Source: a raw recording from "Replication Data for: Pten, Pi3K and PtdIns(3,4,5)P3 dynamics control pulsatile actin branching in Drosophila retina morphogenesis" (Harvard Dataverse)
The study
The authors film living Drosophila retinas (pupal, inferred; exact age not recorded) by confocal microscopy, mostly one projected stack a minute for about an hour. They compare wild-type eyes with pten, Pi3K21B and Rac1 Rac2 mutant eyes, Rac1 overexpression and Pi3K-CAAX clones, using reporters of junctions, F-actin, myosin II, Abi, PIP3, Rac1, Pi3K and Pten. Pi3K makes the membrane lipid PIP3; Pten removes it.

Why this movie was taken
It is one of several recordings of mosaic eyes with Act-FLP-out GAL4 clones expressing a constitutively active Pi3K catalytic subunit (Pi3K-CAAX). Green is tGPH, a GFP-tagged PH domain that senses PIP3; magenta is UAS-RFP, inferred to mark the clones; overlap is white. Ommatidia are seen face-on in a single panel: 83 frames about 60 s apart, 0 to 82 min, 0.133 µm per pixel. No stimulus is recorded. Each frame is a maximum projection of 10 planes 0.43 µm apart, z-aligned, smoothed and downscaled, with fixed contrast. The eye is curved and the slab thin, so dark bands or edges, changes in visible area and fading can reflect focus drift or bleaching; sudden whole-field jumps are probably stage, focus or animal movement.

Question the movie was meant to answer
How is the PIP3 sensor distributed inside and outside the marked clones, and does its signal change over time?

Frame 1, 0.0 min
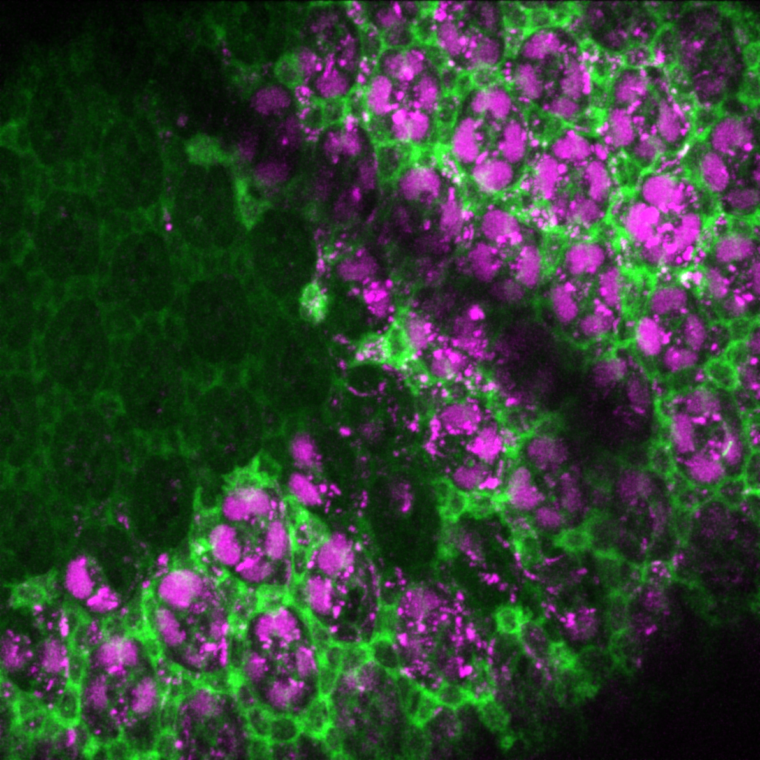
The pupal fly retina is an epithelium of repeating ommatidia. Each has four central cone cells wrapped by two primary pigment cells, set in a shared lattice of secondary and tertiary pigment cells and bristles. In these cells Pi3K makes PIP3 at the plasma membrane and Pten removes it; in other work PIP3 helps control actin and junction remodelling. Here, clones carry membrane-targeted, constitutively active Pi3K, so PIP3 synthesis should escape its normal control, with unmarked neighbours as an internal comparison.

At the start the two populations already differ. In RFP-marked territory, tGPH is strong along lattice cell outlines and also fills some cell bodies, whereas unmarked tissue shows only a faint honeycomb. This fits chronically raised PIP3, although differences in focal depth across the curved eye could exaggerate the gap, and the dark band through the marked region is probably out of focus. RFP fills large bodies, often four per ommatidium, probably cone cells or their nuclei; its puncta may be vesicles. Sensor is weaker inside these ommatidia than in the surrounding lattice. Some border ommatidia have only two marked bodies, and isolated lattice cells are bright beside dim neighbours, suggesting a cell-autonomous effect. One frame cannot show whether PIP3 is steady or fluctuating.

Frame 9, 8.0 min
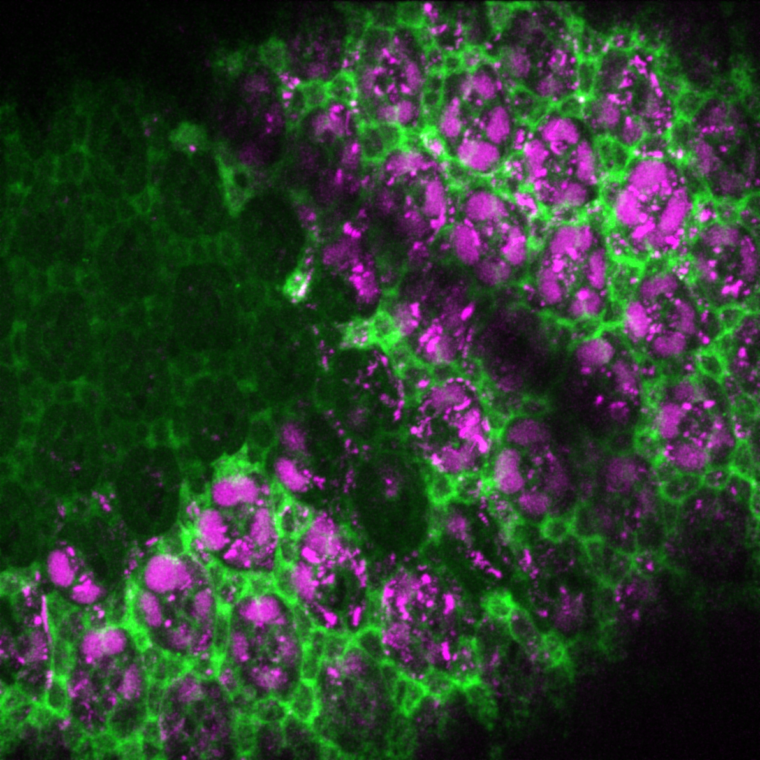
The clone cells keep their high PIP3 state over these eight minutes. tGPH stays strong along lattice outlines in marked territory and faint in the unmarked honeycomb, and the boundary between them follows the same cells despite a small drift of the whole eye. With no obvious clone-wide rise or fall, the simplest reading is a sustained balance in which constitutive Pi3K synthesis outpaces Pten removal, though brief local pulses could be missed. Some clone outlines now look crisper and less filled, most likely because the slab sits at a slightly different depth, so sensor in cell bodies should not be over-read.

The livelier component is RFP: its large bodies persist in each ommatidium, while the small puncta rearrange from minute to minute, sometimes as short streaks or arcs along ommatidial edges. That supports mobile vesicles or endosomes, although individual puncta cannot be tracked at this interval. An isolated bright lattice cell beside dim neighbours becomes slightly shorter, from about 4.9 to 4.0 µm with little change in width, but stays bright, consistent with cell-autonomous PIP3 elevation.

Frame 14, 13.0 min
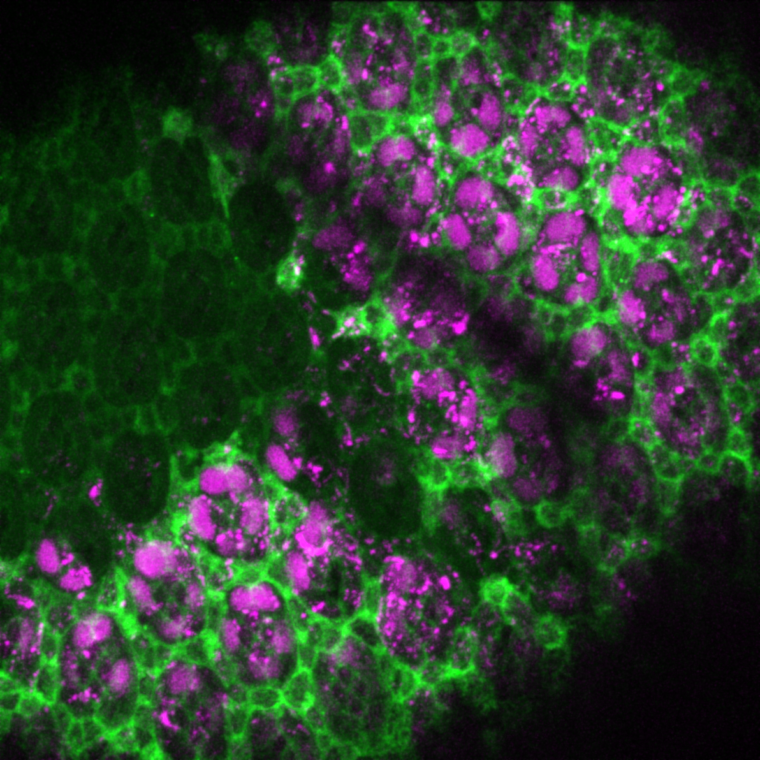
Marked cells still hold PIP3 high, with no clone-wide pulse in this interval. tGPH stays strong along the same lattice outlines, and one especially bright junction between marked ommatidia persists in every frame. The unmarked honeycomb stays faint as the whole eye drifts slightly. This again favours sustained synthesis over slow clone-wide cycling, though a bright spot could also be a cell body or folded membrane lying in the slab, and pulses shorter than a minute would be missed.

A sensor-bright lattice wedge bordering unmarked ommatidia stays broad to 12 min; at 13 min its tip is suddenly drawn out into a thin bright line reaching about 2 µm further between its dim neighbours. It may be extending a brief process along their contact, or a sloping membrane may have entered the slab; its PIP3 signal stays above its neighbours' either way.

Inside marked ommatidia, the large RFP bodies keep their arrangement while puncta around and between them regroup each minute. That contrast fits motile vesicles moving around anchored nuclei or cell bodies, with no sign that the cone cells themselves are rearranging.

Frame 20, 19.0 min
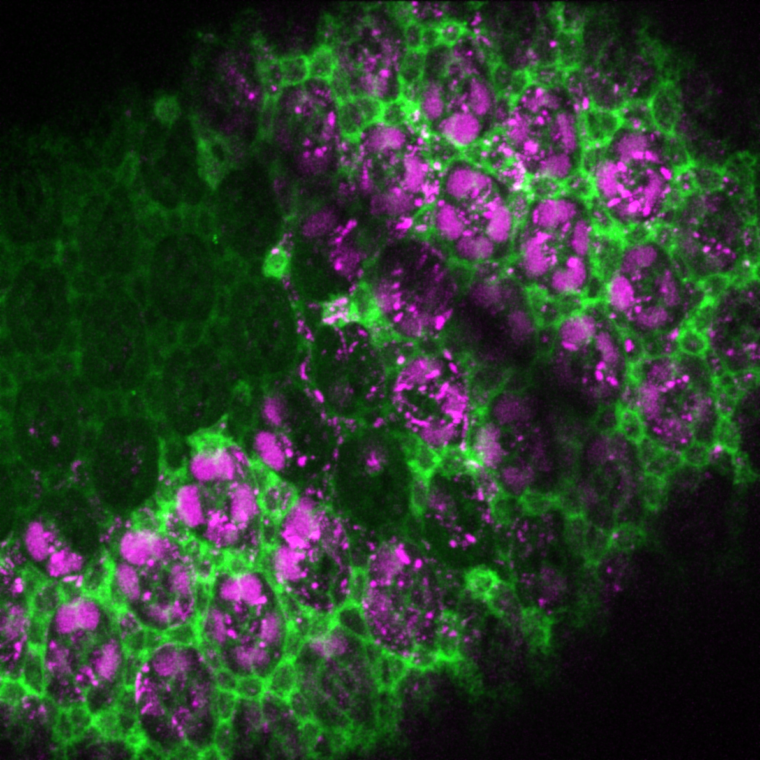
The clone cells still keep PIP3 high: tGPH stays strong along marked lattice outlines and faint across the unmarked honeycomb, with no spread over the border. This adds to the case for sustained production by Pi3K-CAAX.

The thin extension of the sensor-bright lattice wedge beside unmarked ommatidia is shorter at 14 min and gone by 15 min, and the wedge is broad to 19 min. It therefore lasted about two minutes, which suits a transient process or a brief change of optical section better than lasting shrinkage. A nearby isolated marked cell goes from a filled patch with overlapping RFP to a bright rim around a dim centre. That suits membrane-bound sensor seen in clearer cross-section, rather than a proven shift of PIP3.

RFP puncta regroup into short arcs inside ommatidia and a beaded line along the mosaic border, where tGPH is weak. They are probably vesicles confined within thin marked cells, so RFP presence alone does not predict sensor brightness. The large RFP bodies keep their places.

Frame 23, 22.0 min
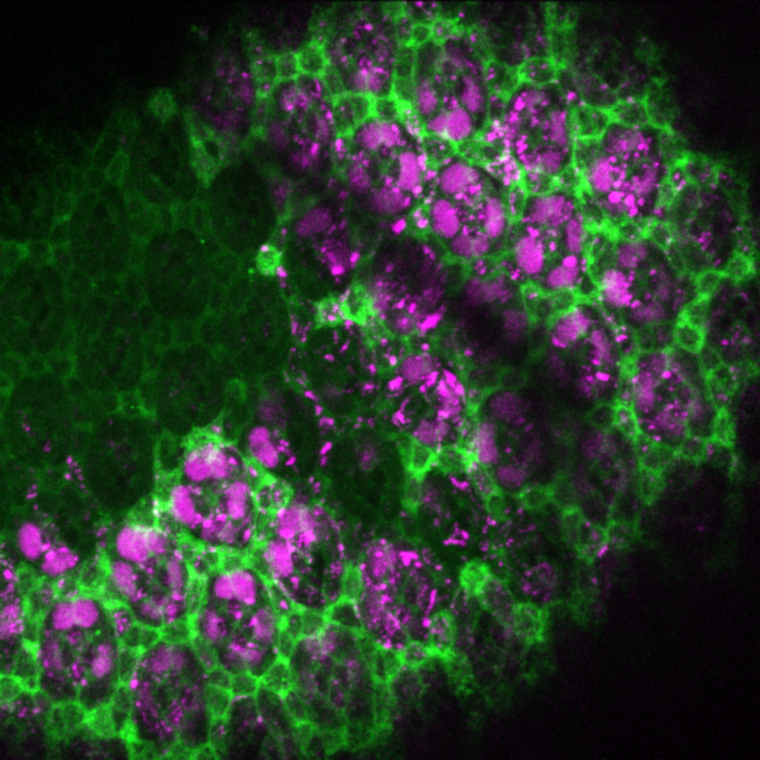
The PIP3-high state holds in the clones for another three minutes: tGPH stays strong along the marked lattice and faint across the unmarked honeycomb, with the border unmoved apart from tissue drift. The sensor-bright wedge beside the unmarked ommatidia also stays broad, so it shows no new extension or narrowing.

The RFP compartments keep reorganising while the sensor pattern persists. In one marked ommatidium, puncta that ringed a dim centre at 19 min are scattered across that centre by 22 min, while large RFP bodies remain around them. Along the mosaic border, the beaded line has broken into scattered spots and short streaks. A lattice cell there that overlapped strongly with RFP loses about a third of its RFP signal between 19 and 22 min, a dip no larger than its earlier minute-to-minute swings, yet its tGPH hardly changes. Vesicles probably moved within the cell or out of the slab, leaving the PIP3-rich membrane behind. This argues against the puncta being the main site of sensor binding, although small focus changes could contribute to their redistribution.

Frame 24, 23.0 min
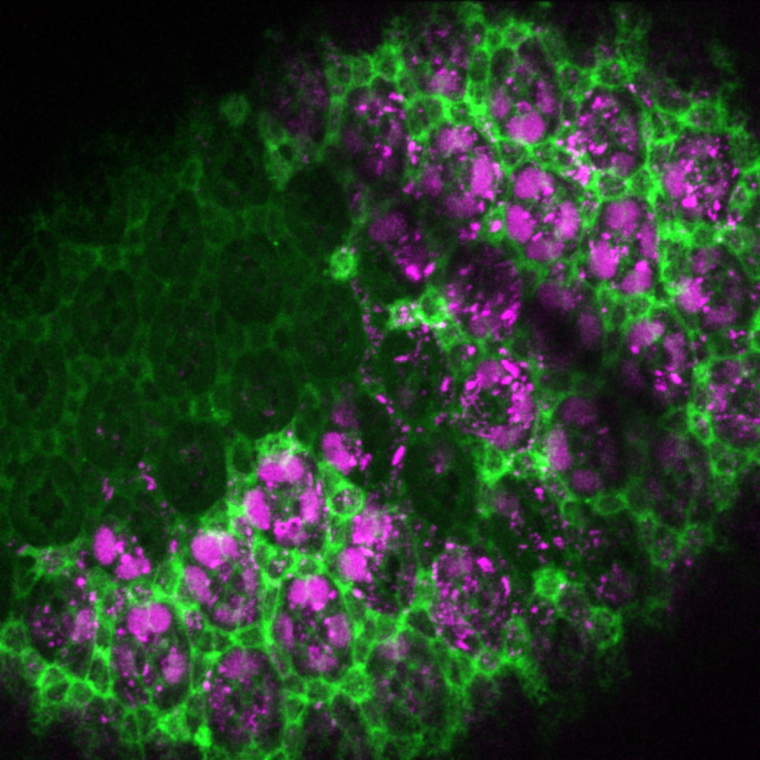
The retina moves as a whole here rather than remodelling. Every ommatidium is displaced sideways together by about 10 µm, roughly three quarters of the ommatidial spacing, within one minute, while neighbours and the mosaic border keep their arrangement. Such a uniform jump is probably animal or stage movement, not cell migration or clone expansion.

The PIP3 difference survives it. Marked lattice cells remain tGPH-bright, and the unmarked tissue newly brought into view has the same faint honeycomb, extending the internal comparison.

Some clone cells show bright rims around dimmer centres. One rounded profile near the border is a ring divided into a dim-centred half and a half holding RFP puncta; it had this form before the jump and keeps it, so the jump did not create it. It may be a bristle group, which in other work sits at lattice vertices (PMC2737617), or adjoining lattice cells. Either way it supports sensor at the cell periphery and RFP in internal compartments.

Puncta keep regrouping: in one marked ommatidium they form streaks and loops around a dim centre, while the large RFP bodies keep their relative places.

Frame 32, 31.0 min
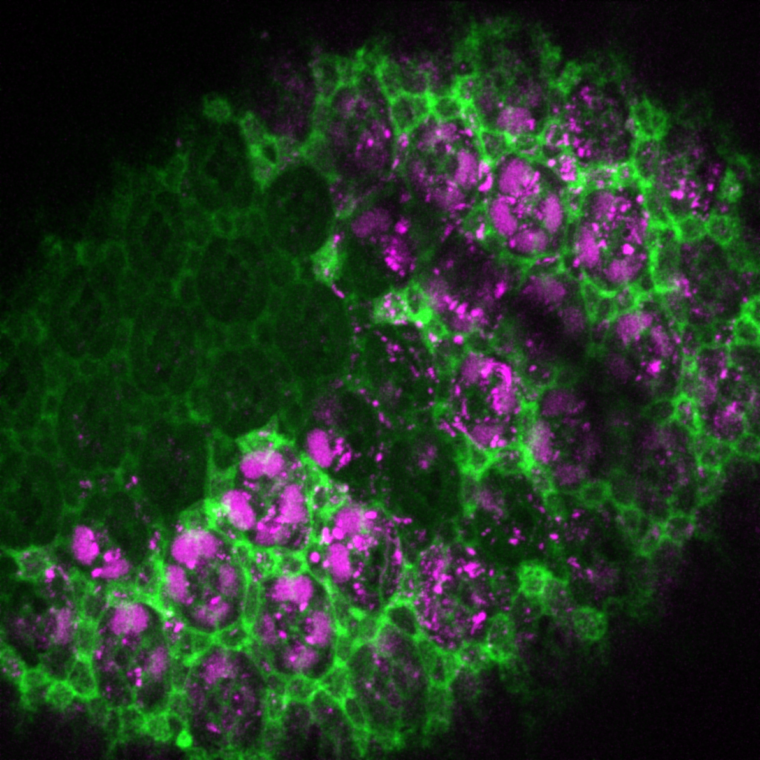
The marked lattice cells keep PIP3 high while some appear to change shape. An isolated tGPH-bright cell beside unmarked ommatidia lengthens from about 4.5 µm at 27 min to 5.4 µm at 31 min as its width falls from 3.6 to 3.1 µm, so it becomes more elongated without losing area. In the divided ring near the mosaic border, the dim-centred half keeps its size while the half with RFP puncta becomes more angular. In other work, pupal lattice cells show repeated contraction and growth of their contacts (PMC12848579), so these cells may be doing the same, but a shift in depth could also reshape their outlines.

tGPH stays bright through these changes and does not spread across the border, so clone PIP3 is not visibly tied to cell shape. Beyond the dark band, the large RFP bodies have dimmed by about a fifth since the start, whereas those nearer the border have not; a slab slowly leaving that side of the curved eye is the likely cause. RFP vesicles keep regrouping: in the partly marked border ommatidium they lie as scattered dots, then form thin arcs around its dim side by 31 min.

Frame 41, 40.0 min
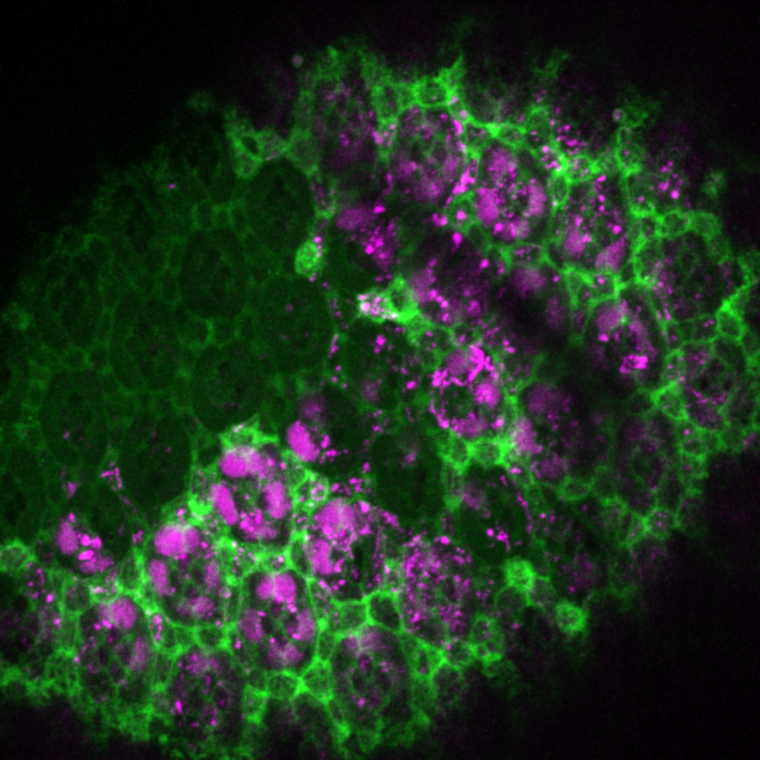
The isolated tGPH-bright cell beside unmarked ommatidia shortens and then enlarges again, while its PIP3 signal stays high. Elongated at 31 min, it is compact at about 9 µm² by 34 min and back to about 11.5 µm², with a rounder outline and dim core, by 37 to 40 min. A change of this size within a few minutes would suit reversible contraction and relaxation. Shifting depth could still mimic this, and no myosin or actin reporter is present to test it. The divided ring near the mosaic border keeps both of its halves, with RFP puncta mostly in one.

tGPH remains strong in the marked lattice and faint in the unmarked honeycomb, so there is still no clone-wide PIP3 pulse. Beyond the dark band, the RFP bodies lose about another fifth of their signal while tGPH outlines there fall only slightly and the clone nearer the border holds both. The slab is probably leaving the cone-cell bodies on that side before it leaves the lattice membranes. RFP vesicles keep redistributing: puncta crowding the centre of one marked ommatidium thin out by 40 min, leaving a dim core between the persistent large bodies.

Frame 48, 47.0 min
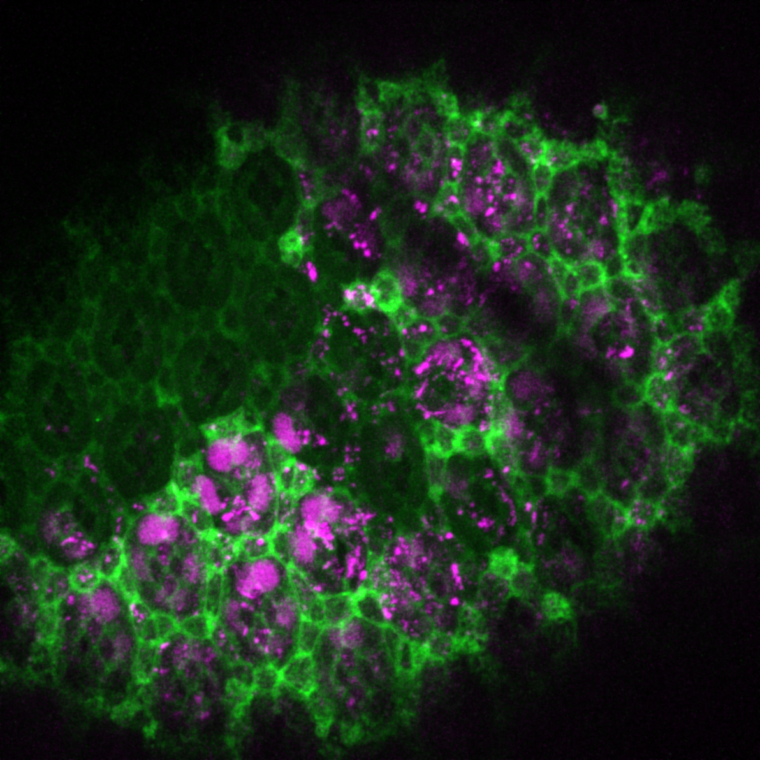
The clones keep PIP3 high, but the RFP-marked cell bodies or nuclei become harder to see across the eye. tGPH still outlines the marked lattice strongly, while the unmarked honeycomb stays faint, so there is no clone-wide pulse. In one marked ommatidium the side and lower RFP bodies fade over several minutes while the upper one stays bright. Beyond the dark band the loss is faster: RFP bodies there drop by roughly 40% from 40 to 47 min, whereas the tGPH outlines around them fall by only about a tenth. Because distant ommatidia change together and the lattice outlasts the bodies, a tilt or depth shift is likelier than loss of RFP, though nuclei could be moving vertically.

Next to the RFP-rich lattice cell at the mosaic border, a tGPH-bright neighbour is already an open ring at 40 min and stays one, at about 9 to 11 µm², with only small changes of outline. It shows no clear contraction or relaxation here. Vesicles keep regrouping: puncta fill the dim core of one ommatidium and trace an arc along the edge of a sensor-dim one at the border.

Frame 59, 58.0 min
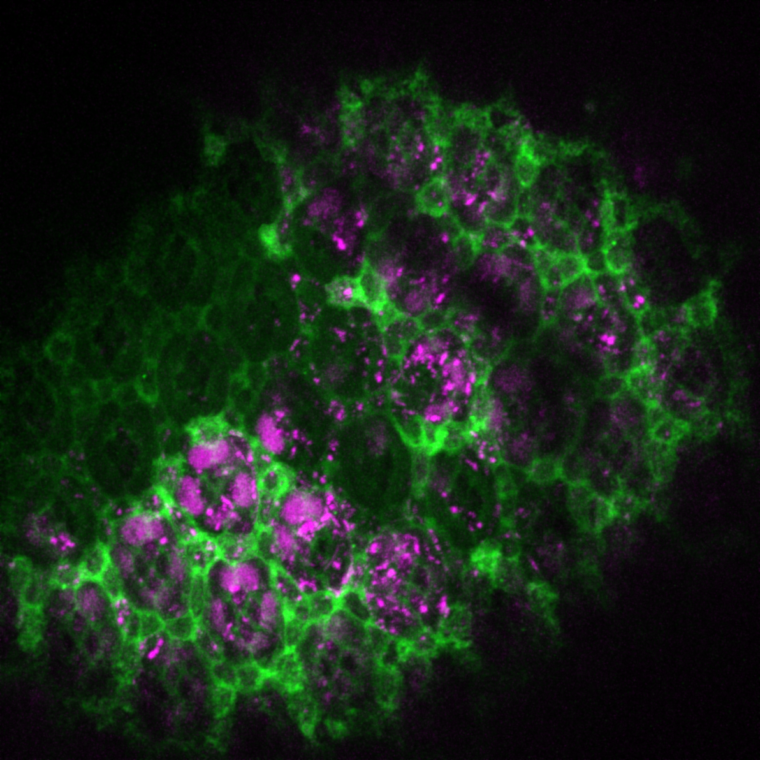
Single PIP3-high cells change outline out of step with one another while the clone-wide PIP3 state holds. The isolated tGPH-bright cell beside unmarked ommatidia goes from rounded to elongated, about 3.9 by 3.4 µm at 47 min and 5.2 by 2.6 µm at 58 min. The ring-shaped neighbour of the RFP-rich border cell lengthens slightly without losing area. Between two marked ommatidia, the divided ring simplifies: its puncta-bearing half looks bright and filled at 54 min and has shrunk to a thick bright edge by 58 min, leaving one clear ring whose dim-centred half has hardly changed size. One member of the group may be contracting or being covered by its partner, or it may be dropping out of the slab.

tGPH remains strong in the marked lattice and faint in the unmarked honeycomb, so sustained synthesis is still the simplest reading. In one clone ommatidium, faint RFP side bodies become clear again as its upper one dims slightly, supporting a changing depth rather than RFP loss. Vesicles keep regrouping, and the RFP-rich border cell ends with only a small spot of overlap but bright sensor, so PIP3 again does not follow the puncta.

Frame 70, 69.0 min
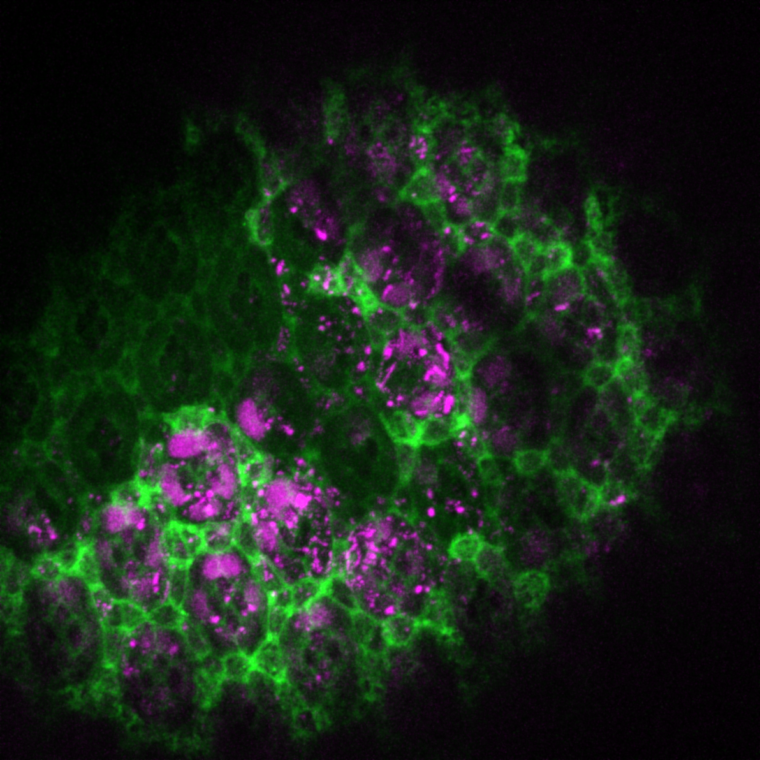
The isolated PIP3-high cell beside unmarked ommatidia now changes most. From 58 to 69 min it is drawn out into a thin crescent nearly 6 µm long, and its peak tGPH signal falls by about a third while the unmarked honeycomb next to it barely dims. The cell may be losing sensor or PIP3, or moving out of the slab; one projected channel cannot tell these apart.

Elsewhere, shape changes are uneven. The single ring between two marked ommatidia looks taller at 65 to 67 min and more angular at 69 min, but its dim centre shrinks only slightly, to about 7 µm². Across the upper ommatidium, a compact lattice profile opens into a broad ring, mostly after 64 min. These two do not touch, so no trade of area between them is shown; local relaxation or a changed cut could open the second.

tGPH stays strong on clone membranes overall, so PIP3 still does not visibly track shape across the clone. Dimming at the eye's outer edge continues in both signals and is probably tissue leaving the slab, since the central clone nearly holds its signal and the unmarked honeycomb stays faint. RFP vesicles briefly line up along a sensor-dim border ommatidium near 62 min, then scatter.

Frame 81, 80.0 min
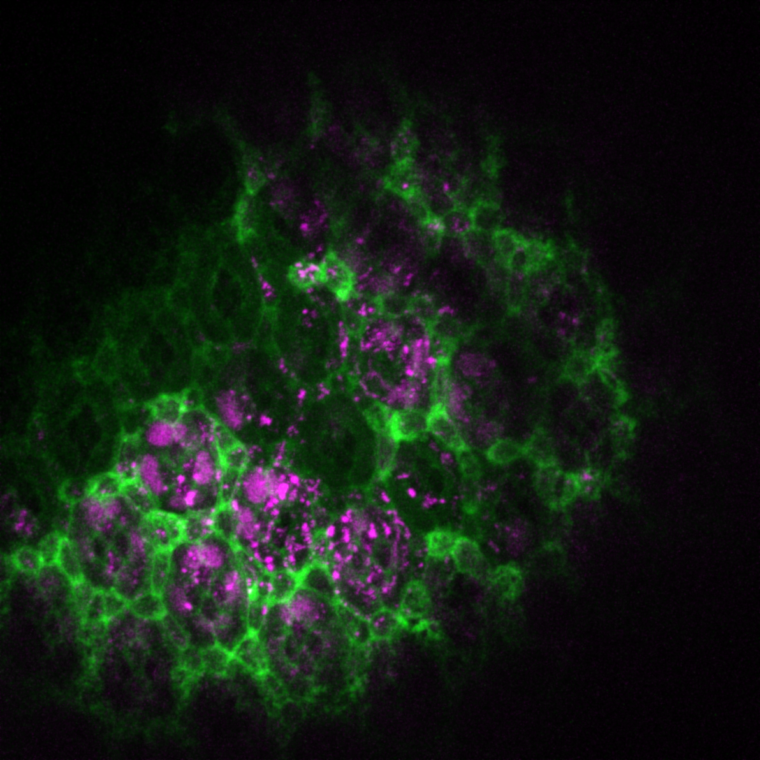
The PIP3-high state persists in the clones while individual lattice cells keep changing shape. The profile between marked ommatidia that had opened into a broad ring by 69 min closes to a compact, more filled patch by 80 min. Meanwhile, the RFP-rich cell at the mosaic border and its neighbour, drawn out and angular at first, round up mostly after 74 min into a side-by-side pair with bright tGPH rims and RFP puncta inside. The isolated cell beside unmarked ommatidia stays a thin crescent and dims a little further, now in step with the honeycomb around it. The opposite changes fit local contraction and relaxation, though the eye's depth is changing too.

Both tGPH and RFP fade toward the eye's margins, in marked and unmarked tissue alike, so tissue leaving the slab, perhaps with bleaching, is likelier than falling PIP3. Clone outlines beyond the dark band lose about a third of their tGPH, while central clone outlines lose only about a tenth and remain well above the unmarked honeycomb.

In one puncta-rich clone ommatidium, RFP vesicles go from crowded to more peripheral arcs by 78 to 80 min, without a matching change in the surrounding sensor.

